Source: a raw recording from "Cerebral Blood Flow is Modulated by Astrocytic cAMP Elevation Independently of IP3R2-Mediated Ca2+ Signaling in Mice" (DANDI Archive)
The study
The authors ask whether a rise in astrocyte cAMP changes the diameter of brain blood vessels, and whether that needs calcium release through IP3R2. In the test mice, astrocytes carry bPAC, a bacterial enzyme that makes cAMP under blue light.

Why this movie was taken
It is one of many recordings, from the control group compared with bPAC mice; the record does not say exactly what the controls expressed besides the sensor. Awake female C57BL/6j mouse, 11 weeks; somatosensory cortex from above, one-photon macroscope. Left panel: fluorescence of Pink Flamindo in astrocytes, brighter when cAMP rises; vessels are dark, single cells not resolved. Right panel: smoothed brightness change from the first 18 s (mid-grey none, white brighter, black dimmer; range ±12%). Blood volume, movement and bleaching also alter brightness; motion and bleaching are uncorrected. Blue light 18.9 to 19.9 s; an even flash then is light leaking into the camera. Clip 0 to 119.2 s, 150 frames, 0.8 s apart, each averaging 4 raw frames (5 Hz); it is an excerpt of a longer recording. Scale not recorded; the view may be rotated or mirrored.

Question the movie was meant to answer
In a control mouse, does the astrocyte cAMP signal or the appearance of the vessels change after a blue-light pulse, and if so when and where?

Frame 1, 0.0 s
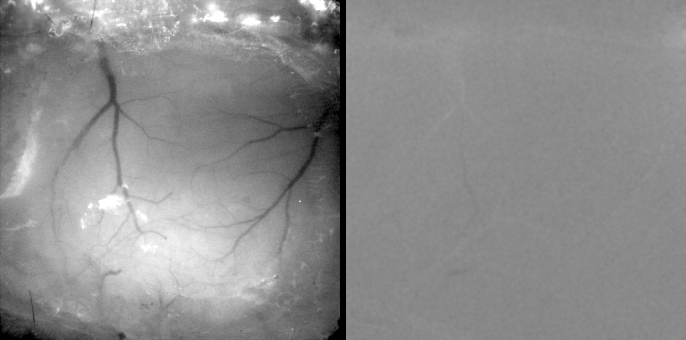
Astrocytes in this awake mouse's cortex tile the tissue between blood vessels and wrap them with endfeet, so they sit between neurons and vessel walls. Their cAMP normally rises when Gs-coupled receptors, such as β-adrenergic receptors, activate adenylyl cyclase, and falls as phosphodiesterases break it down. Arteriole diameter is set separately by smooth muscle tone, which in awake animals drifts with arousal and slow vasomotion.

Pink Flamindo reports the pooled cAMP of many astrocytes here. Two branching surface vessel trees stand out dark, mainly because haemoglobin absorbs light; their shape alone does not tell me whether they are arteries or veins. The uneven brightness between them probably reflects sensor expression and illumination more than local cAMP.

The coming blue pulse tests what light does in a control animal. In other work, blue light alone has relaxed vascular smooth muscle in mice without any opsin, so a vessel response here would not require bPAC.

For now the cortex is at rest, before the light. The change map is almost uniformly neutral, so astrocyte cAMP is close to its baseline average. Faint lines, darker along one trunk and a short vessel and paler along some branches, mean only slight differences in vessel calibre, blood content or brain position.

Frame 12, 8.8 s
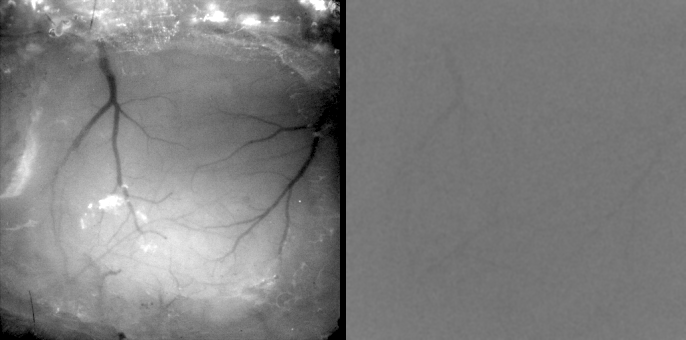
The resting cortex fluctuates on its own before any light, in the tissue as well as the vessels. The tissue brightens to about 2% above baseline at 4.0 s and then falls to about 1% below by 8.8 s. Both vessel trees pale with it at 2.4 to 4.0 s, standing out from the tissue beside them by about half a percent at 3.2 s. By 5.6 s both are darker than their surroundings, most clearly the left tree and the short vessel below it. The pattern almost vanishes at 7.2 s, and several branches are faintly dark again by 8.0 to 8.8 s.

The sign changes along whole branches without any measurable sideways shift of the brain, which fits small swings in blood absorption. Arousal and vasomotion probably drive them.

The tissue swing need not mean that astrocyte cAMP rose and fell. It is spread over the field, no region of astrocytes stands out, and less blood absorbing light would also brighten the tissue. Any response to the light must exceed these swings of about 2%.

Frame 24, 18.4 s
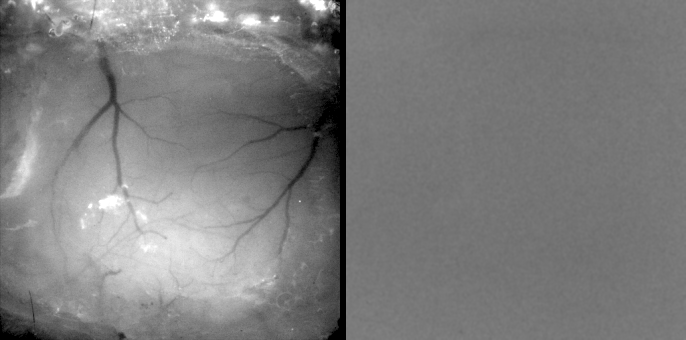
The resting cortex keeps fluctuating, and its tissue now sits lower than at the start: it averages about 1% above baseline over the first 8 s but about 1% below over the last 4 s before the pulse. That lower level is the fair reference for any response to light. The central branch of the left tree and the short vessel below it turn slightly paler at 9.6 s, and the branch pales again weakly at 16.0 to 16.8 s, fading within a second or two. A momentary fall in blood absorption would do this. At 10.4 s a fine branch beyond the left tree's tips is dark while the central branch is still pale, so the vessels do not all change together.

The tissue as a whole brightens and dims by about a percent within a second or two. Astrocyte cAMP usually changes over many seconds, so blood is the likelier cause. A weak lamp flicker is less likely, since an anaesthetised recording of this animal is about ten times steadier. By 18.4 s the vessel pattern has nearly vanished, and no patch of astrocytes stands out.

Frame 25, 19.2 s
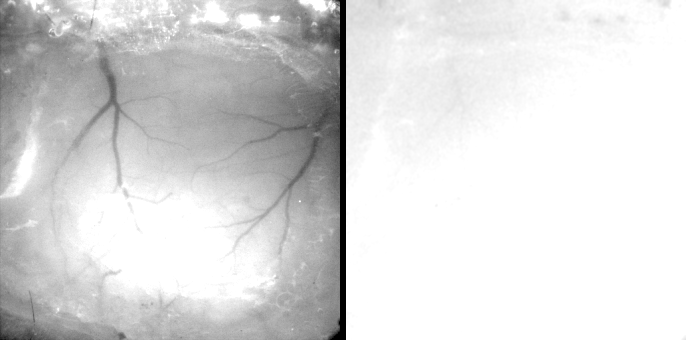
The cortex is now under the blue pulse, and its astrocyte cAMP cannot be read while the light is on. Nearly the whole tissue jumps past the top of the ±12% range within one frame, including the non-brain rim. cAMP has to be synthesised and then bind the sensor, which usually takes seconds, so this jump is light leaking into the camera. The leak is weaker toward the base of the left vessel tree, which probably reflects uneven lighting rather than a responding group of astrocytes.

The main trunks keep their course and show no change in width; the finest branches near the brightest tissue are lost in glare. Any smooth muscle relaxation by light would probably take longer to show.

The test begins once the light is off. Even then, a brief brightening would not prove a cAMP rise. Pink Flamindo is built on mApple, and red sensors of that kind can be photoactivated by blue light, although in cultured cells with Pink Flamindo alone a blue laser caused little increase [PMC5544736].

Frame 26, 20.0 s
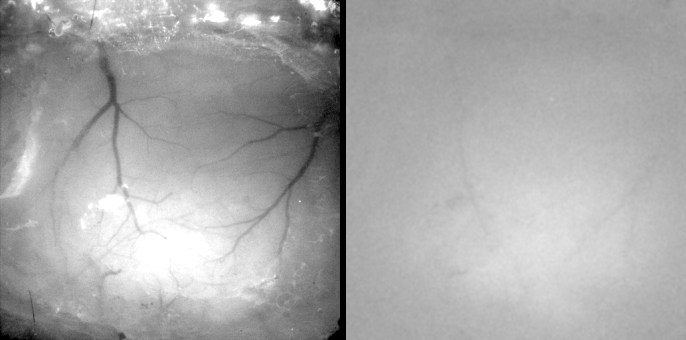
Astrocyte signal is readable again now that the pulse has ended, and most of the jump has gone within one frame, much faster than astrocytes usually clear cAMP. That confirms most of it was leaked light. The fine branches lost in glare are back along their old courses.

A residue remains: the field stays about 6% above baseline, reaching about 8% in the tissue beyond the tips of the left tree and fading toward its base. It spreads smoothly and also lifts the non-brain rim by roughly 3 to 5%, so much of it is probably leak from the end of the pulse caught in this average. Photoactivated sensor or a real early cAMP rise could add to it. A decay over the next frames would favour the first two; growth would favour cAMP.

The left tree's central branch, its side twigs and the right trunk brighten less than the tissue around them. Blood carries no sensor, so this alone need not mean dilation, and the trunks show no widening.

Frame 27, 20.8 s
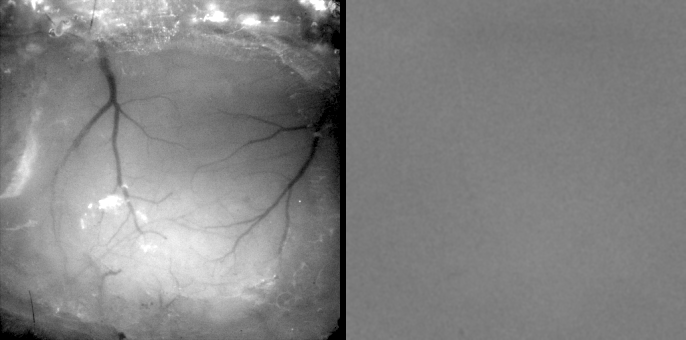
Astrocyte cAMP shows no early rise: less than a second after the pulse, most of the remaining signal has gone and the tissue as a whole is back at its baseline average. A cAMP rise would probably have persisted or grown, since phosphodiesterases usually take many seconds to clear it. Nearly all of the earlier residue was therefore leaked light.

A small remnant survives, however. The tissue beyond the left tree's tips is still about 1% brighter than just before the pulse, while the dark corners outside the brain are not. Leak should have lit the corners too, as it did at 20.0 s, so this remnant may be slightly photoactivated sensor still relaxing; it is within the resting swings and cannot be told from a tiny cAMP change in one frame.

The vessels' weaker brightening at 20.0 s has largely disappeared with the residue, so it most likely came from blood absorbing the leaked light rather than from dilation. Only the short vessel below the left tree stays faintly dark. This rules out only a large, immediate response; receptor-driven cAMP synthesis or smooth muscle relaxation could still emerge.

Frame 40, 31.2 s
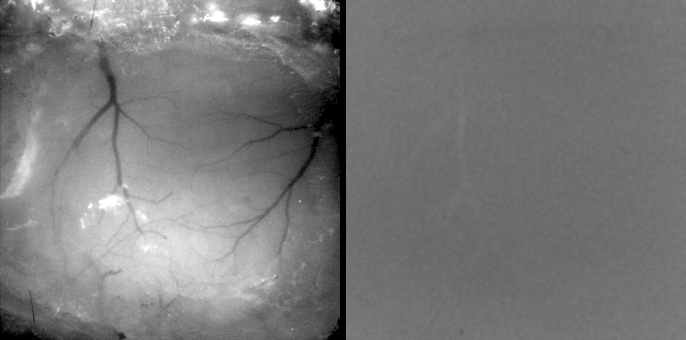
The vessels, rather than the astrocytes, change in the ten seconds after the light, but only slightly. From about 21.6 s the left tree is faintly paler than the tissue beside it. A clear paling then comes at 28.0 to 29.6 s, peaking at 28.8 s when the left trunk stands about 0.8% above its surroundings and the right tree about half as much, and it is gone by 30.4 s. It resembles the paling at 3.2 s in size and duration, so it needs no light to explain it.

Paler vessels absorb less light, through lower blood content or a change in oxygenation. Direct relaxation of smooth muscle by light should instead widen and darken arterioles, as blue light does in naive mice [PMC5290324]; the trunks keep their width. Arousal, perhaps from seeing the flash, or spontaneous vasomotion remain possible, and one pulse cannot separate them.

Astrocyte cAMP shows no detectable rise. The small remnant of the flash is gone by 21.6 s, and the tissue holds about 1% below baseline, its level just before the pulse. A brief return to baseline at 29.6 s reverses by 30.4 s, too fleeting to count as a cAMP response.

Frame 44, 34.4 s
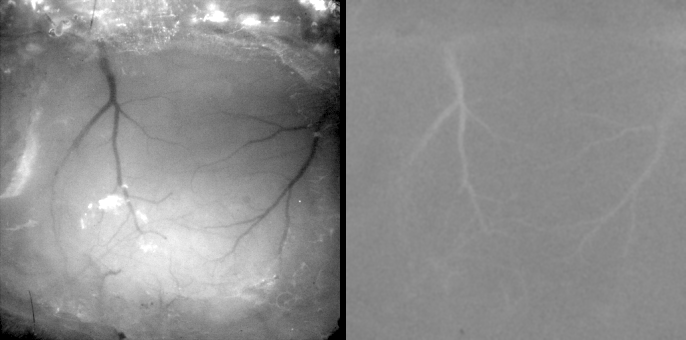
The vessels pale again, more strongly and widely than in the first episode. The left trunk and main branches lead from 32.0 s, the right tree clearly joins by 33.6 s, and by 34.4 s both stand about 2% above baseline, down to many side twigs. The short vessel below the left tree, often dark earlier, also pales at 33.6 s.

Less light absorbed by blood could do this, and arousal-driven noradrenaline or slow vasomotion might lie behind it. A second wave about 15 s after the pulse argues against one simple response to light. The outlines of both trunks stay within about 2% of their resting width. Defocus strong enough to pale them this much should have widened them by about 15%, and constriction strong enough should have narrowed them, so a change in the blood itself, such as its haemoglobin content or oxygenation, fits better.

The tissue rises from about 1.5% below baseline to about 1% above, evenly and out to the rim, just after the vessels begin to pale. With no patch of astrocytes standing out, lower blood absorption explains it at least as well as cAMP.

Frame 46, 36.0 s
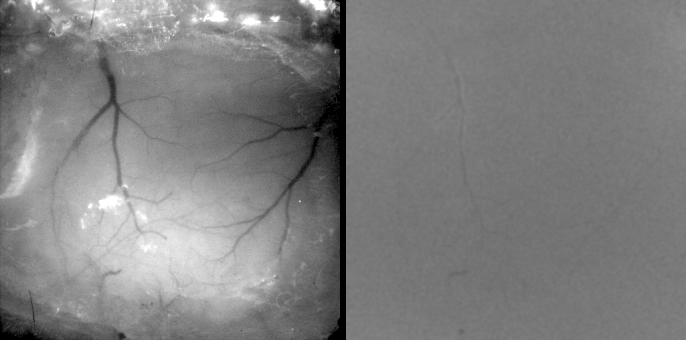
The vessels' second paling ends quickly, and they return to about their resting blood absorption within 1.6 s. By 35.2 s the side twigs and most of the right tree have faded into the tissue, leaving only the left trunk and the upper parts of its branches faintly pale. By 36.0 s the left tree's central branch is a thin line slightly darker than baseline, and the short vessel below it is dark again.

A return of normal blood content or oxygenation could do this. The vessel outlines are 3 to 4% narrower than at rest at 36.0 s, so a slightly sharper focus or slight constriction probably also contributes. Along the left trunk, thin pale and dark lines now run side by side, but the brain has shifted by no more than about 1% of the trunk's width, so this remaining pattern is weak evidence for anything.

The tissue falls evenly from about 1% above baseline to about 1% below. Astrocytes usually clear cAMP more slowly, so this supports blood, or a small movement, behind the earlier rise as well.

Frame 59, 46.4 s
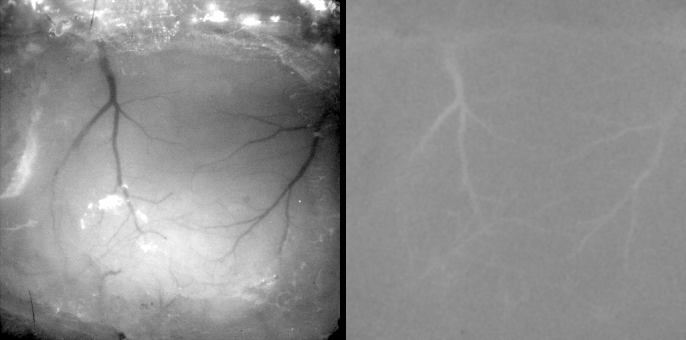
The vessels keep cycling between paler and resting states, about as strongly as at 34.4 s. From near-resting at 37.6 s, the left tree is pale again at 38.4 s, and both trees are at 41.6 s; they are back near baseline at 43.2 s. The left tree then leads at 44.8 s, and by 45.6 to 46.4 s both trees and the fine vessels beyond the left tree's tips are pale.

Peaks at 34.4, 38.4, 41.6 and 45.6 s, about 4 s apart, fit an ongoing rhythm better than one response to the pulse, and the weak palings before the light had a similar spacing. Vasomotion in awake mice is usually nearer 0.1 Hz, though vessels can be driven to oscillate at 0.25 Hz by a visual stimulus [PMC11023696]. A faster rhythm such as breathing, sampled too slowly, could also appear this way. The trunks neither shift nor widen with the paling, so movement and defocus explain little of it.

The tissue swings between about 2% below baseline and 1.5% above, lagging the vessels by up to a frame. In other work, astrocyte cAMP needed more than 10 s of noradrenergic axon stimulation to rise [PMC6981284], so these fast swings are poor evidence for cAMP.

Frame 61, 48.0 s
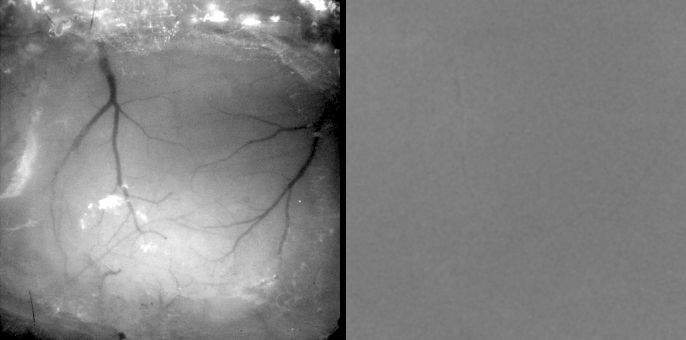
The vessels end this paling as quickly as the one at 34.4 s, and both trees are back near their resting absorption within 1.6 s. Most of the recovery comes in the first 0.8 s: by 47.2 s the right tree has all but merged into the tissue, and only the left trunk's fork and the fine vessels beyond that tree's tips stay faintly pale. By 48.0 s little remains except a thin dark and pale trace along the left central branch, probably a very slight residual shift of the brain.

A return of blood content or oxygenation could restore absorption. The pale line along the upper edge of the exposed cortex fades with the vessels, and the vessel outlines are 2 to 4% narrower than at rest at 48.0 s, so a slightly sharper focus may contribute at this moment. It does not explain the paling itself, during which the outlines had not widened.

The tissue falls evenly from about 1.5% above baseline to slightly below it. That is fast for astrocyte cAMP clearance, and no astrocyte patch lags behind, so there is still no evidence of a cAMP response.

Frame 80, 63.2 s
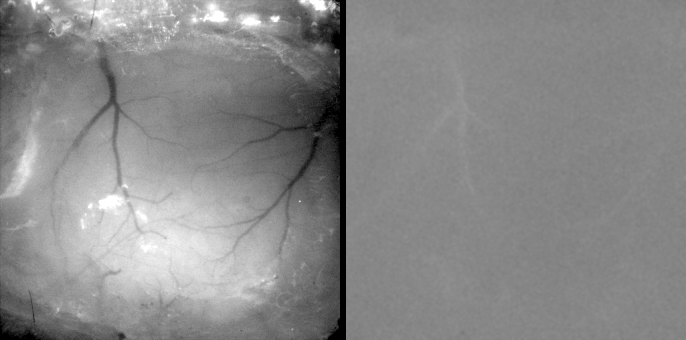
The vessels first overshoot into a darker state and then pale repeatedly. At 48.8 s both trees and many fine branches are darker than the tissue beside them, while the tissue itself is about 2% below baseline. By 50.4 s both trees are pale, down to fine vessels beyond the left tree's tips. The pattern is nearly gone at 52.8 s, and returns at 54.4, 57.6 and 62.4 s, fading between; the 62.4 s peak is as strong as that at 50.4 s. By 63.2 s mainly the left trunk and fork remain.

This continues the rhythm of roughly 4 s. The dark phase makes it a swing in both directions, as more and then less blood absorption would produce, rather than repeated constriction alone. The trunks keep their position and nearly their width, so movement is a minor contributor.

At 57.6 to 61.6 s the vessels pale while the tissue stays slightly below baseline, so the two are only partly in step. This argues against a field-wide illumination change. The tissue is about 1% above baseline at 62.4 s and 0.6% at 63.2 s, evenly and within its earlier swings, so there is no sign of a delayed astrocyte cAMP rise.

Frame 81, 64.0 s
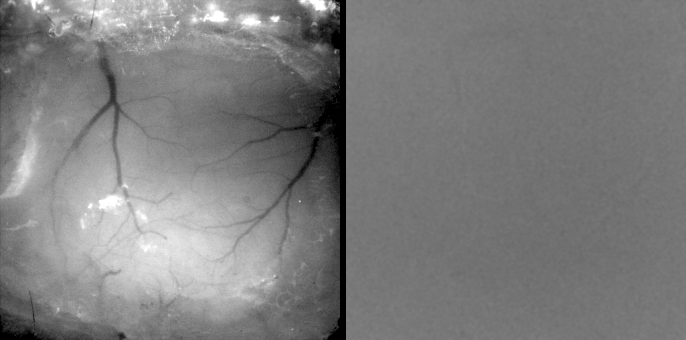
The vessels end the paling that peaked at 62.4 s and return close to their resting blood absorption within 0.8 s. The left trunk and fork, still slightly pale at 63.2 s, now merge almost completely into the tissue, leaving only a barely visible trace near the trunk, and the right tree shows no pattern. A swing back in blood content or oxygenation could finish the episode this way. Neither trunk changes in width or position.

The tissue drops from about 0.6% above baseline to about 1% below, almost evenly and out to the rim. Astrocytes would probably not clear cAMP so fast or so uniformly. Blood absorption across the surface is a reasonable cause, since light scattered from the brain also reaches the rim. Lamp flicker is less likely, because this animal's tissue is about ten times steadier in an anaesthetised recording. Some 44 s after the pulse, there is still no sustained sensor rise and no lasting vessel change.

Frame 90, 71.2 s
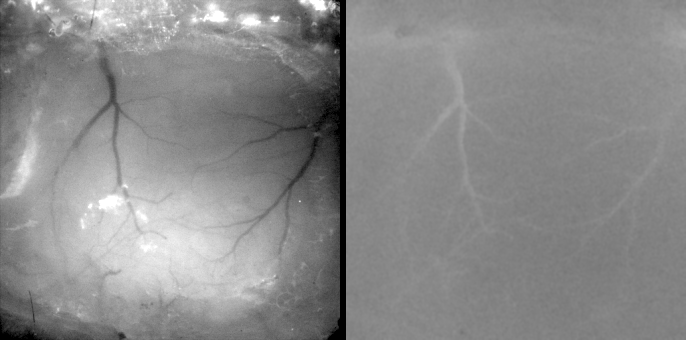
The vessels keep their rhythm and build to one of their strongest and widest palings so far. Small palings come at 64.8 and 67.2 s, the right tree joining clearly at the second. By 68.8 s the right tree has faded while the left persists weakly. Both then build again, the left from 69.6 s, and by 71.2 s side twigs and the fine vessels beyond the left tree's tips are pale too.

Waves of lower blood absorption, driven by vasomotion or arousal, could do this. Neither trunk narrows as marked constriction should make it, nor widens as defocus would. The upper edge of the exposed cortex does brighten at 70.4 and 71.2 s, so the brain or the window's margin may also have moved slightly, but the trunk shifts by only about 2% of its width. The left tree's repeated lead may only mean that its wide, dark trunk shows small changes first.

The tissue rises from about 0.5% below baseline to about 0.6% above, not steadily but dipping at 68.8 s with the vessels. With no distinct astrocyte patch, this is not evidence of a cAMP rise, and 51 s after the pulse it is unlikely to be a light response.

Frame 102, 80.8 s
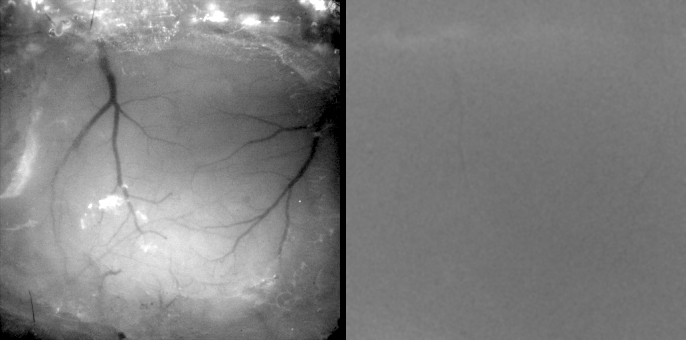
The vessels stay mostly pale longer than before, from about 70.4 s to 79.2 s, then return to resting absorption within 1.6 s. The paling still pulses: both trees weaken together at 73.6 s, peak at 75.2 s and again near 77.6 s. By 80.8 s only a faint dark line follows the left central branch.

A spell of arousal that shifts blood content or oxygenation could last this long. The upper edge of the exposed cortex also brightens in this spell, yet it stays bright at 80.8 s when the vessels are back at rest. A small change in the brain's position or in the window's margin therefore began here and persists, but it does not set the vessel pattern. At 72.8 s thin pale and dark lines run side by side along the left trunk and central branch, and the outlines are 5 to 7% narrower, so a slight shift or focus change adds to the pattern at that moment.

The tissue lies between about 0.3% below and 1.5% above baseline for this spell, long enough for a small cAMP change. Yet it falls evenly to about 1% below with the vessels, too fast for usual astrocyte cAMP clearance, so blood explains it better.

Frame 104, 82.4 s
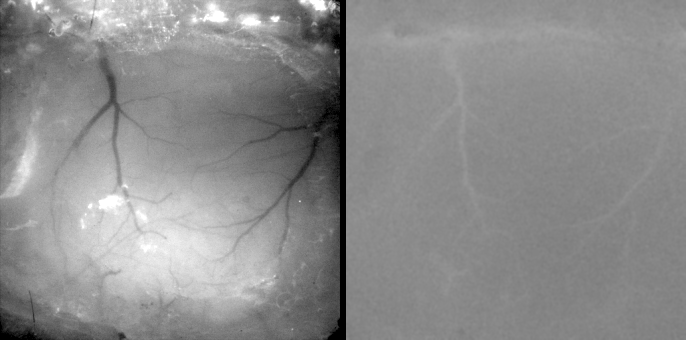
The vessels pale again almost at once, so the recovery at 80.8 s was a brief interruption rather than the lasting end of the long episode. By 81.6 s the left trunk and central branch and the right trunk are pale together, without the left tree's usual clear lead. By 82.4 s the right tree's upper branches and the short vessel below the left tree are pale too.

Renewed constriction is a poor explanation: an onset within 0.8 s in both trees is fast for smooth muscle, and neither trunk narrows. The trunks do not widen or shift appreciably either, so defocus and brain movement also fall short. Falling blood absorption at constant calibre, perhaps part of the same rhythm, fits best. The upper edge of the exposed cortex was already bright at 80.8 s and brightens only a little more, so it follows the vessels weakly.

The tissue rises fairly evenly from about 1% below baseline to about 1% above. No astrocyte patch stands out, so this gives no evidence of a cAMP rise.

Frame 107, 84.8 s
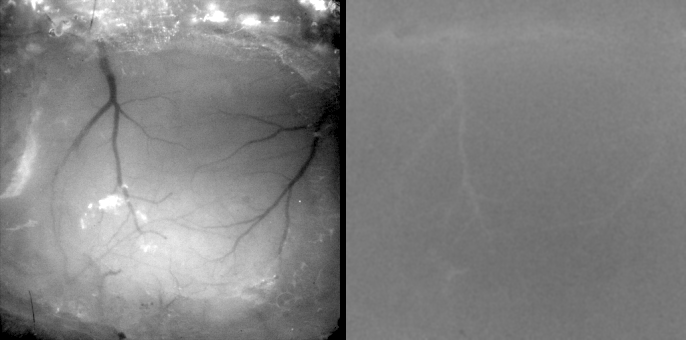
The vessels drop their paling within 0.8 s and then rebuild it weakly over the next 1.6 s, the left tree again more strongly. At 83.2 s both trees have almost merged into the tissue. By 84.0 s the left central branch and the short vessel below that tree are faintly pale, and by 84.8 s the left trunk, fork and some twigs have joined, with the right trunk following.

Smooth muscle tone seldom swings this fast, and the trunks change neither width nor position. The upper edge of the exposed cortex stays bright throughout, so the small lasting displacement there does not drive the swing. A change in blood content or oxygenation at nearly constant calibre remains the best account, though its driver is unknown.

The tissue falls to slightly below baseline by 83.2 s and stays there while the vessels pale again. It is lowest between and below the trees, about 1% below baseline, and near baseline toward the upper edge. Illumination flicker alone cannot make the vessel pattern. Astrocyte cAMP shows no rise.

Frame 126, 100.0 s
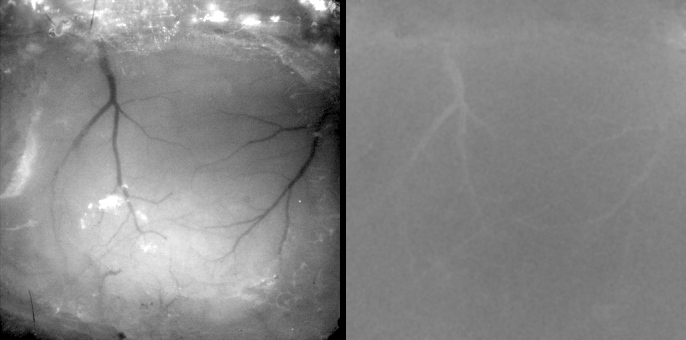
The vessels' swings become small for several seconds and then grow into another broad paling, about 80 s after the pulse. The left tree stays faintly pale to 88.8 s and is at rest only at 89.6 to 90.4 s. A thin pale line then returns along the left central branch at 91.2 to 95.2 s, with the right tree weaker. Both trees pale at 96.0 s, ease at 97.6 s, and by 100.0 s both stand out, with the left trunk stronger than its branches.

Paling across the trunk's width fits lower blood absorption, perhaps from vasomotion or arousal, better than a sideways shift. The upper edge of the exposed cortex has lost most of its brightening by 96.8 s, while the vessels pale, so edge and vessels again part company. At 99.2 s the edge brightens sharply once more, the left trunk's outline is about 9% narrower, and by 100.0 s the cortex's margin beyond the right tree changes patchily, so some movement probably begins here.

The tissue rises from about 1% below baseline at 95.2 s to around it at 100.0 s, without a distinct astrocyte patch, so there is still no evidence of a cAMP response.

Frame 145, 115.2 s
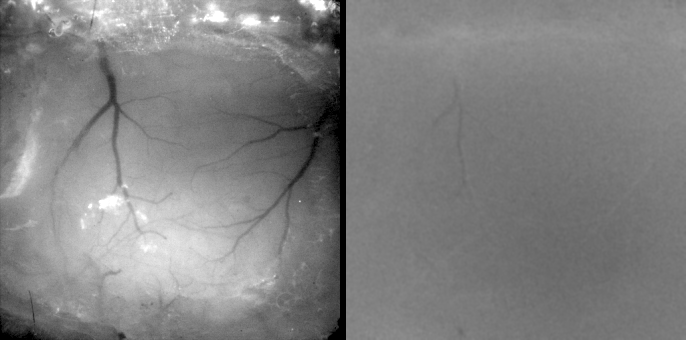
The brain makes its one clear movement, and the vessels then swing from pale to dark. At 100.8 to 101.6 s it shifts sideways by about 5% of the left trunk's width, leaving paired light and dark edges on the small bright structures at the cortex's margin. The left trunk is palest at 100.8 s, so part of that peak is movement. The brain returns by 102.4 s, yet the left trunk stays pale to 107.2 s and the right tree is pale at 104.8 and 107.2 s, while the left central branch has already returned to rest.

At 108.8 to 109.6 s the whole left tree turns darker than its surroundings, with the fine vessels between the trees and, more weakly, the right tree. More blood absorption would fit. The trunk's outline is about 2% wider, but it was already so at 104.8 s while pale, so width does not follow the darkening. Afterwards only thin dark lines remain on the left tree, fading and returning to 115.2 s. A direct light effect some 90 s after the pulse is unlikely.

The tissue falls to about 1.5% below baseline between and below the trees, but stays near baseline elsewhere. More blood, bleaching or slightly lower astrocyte cAMP could cause this; a delayed cAMP rise is not seen.

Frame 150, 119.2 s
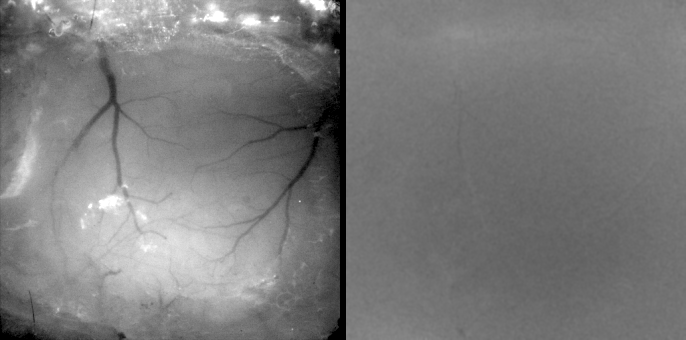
The vessels flip between slightly paler and darker than baseline without settling into a new state. The left trunk and right tree are pale at 116.0 s and still at 116.8 s, the left central branch less so. They fade at 117.6 s, the left central branch is dark at 118.4 s, and the pattern nearly vanishes by 119.2 s. Smooth muscle seldom reverses its tone so fast, and neither trunk changes clearly in width or position, so blood content or oxygenation probably swings at nearly constant calibre.

The tissue ends about 1.6% below baseline, and about 2.3% below in the region between and below the trees. It was near baseline at 116.8 s, so the ending is mostly the low point of one more swing; the extra dimming of the central region is the part that persists. Bleaching, more blood or slightly lower astrocyte cAMP remain possible causes of that.

Over the 99 s since the pulse, astrocytes in this control show no detectable sustained cAMP rise, and the vessels show no lasting change. Their palings recur long after the light, so an ongoing rhythm, perhaps linked to arousal, explains them better, though one pulse cannot exclude a small early vessel effect.

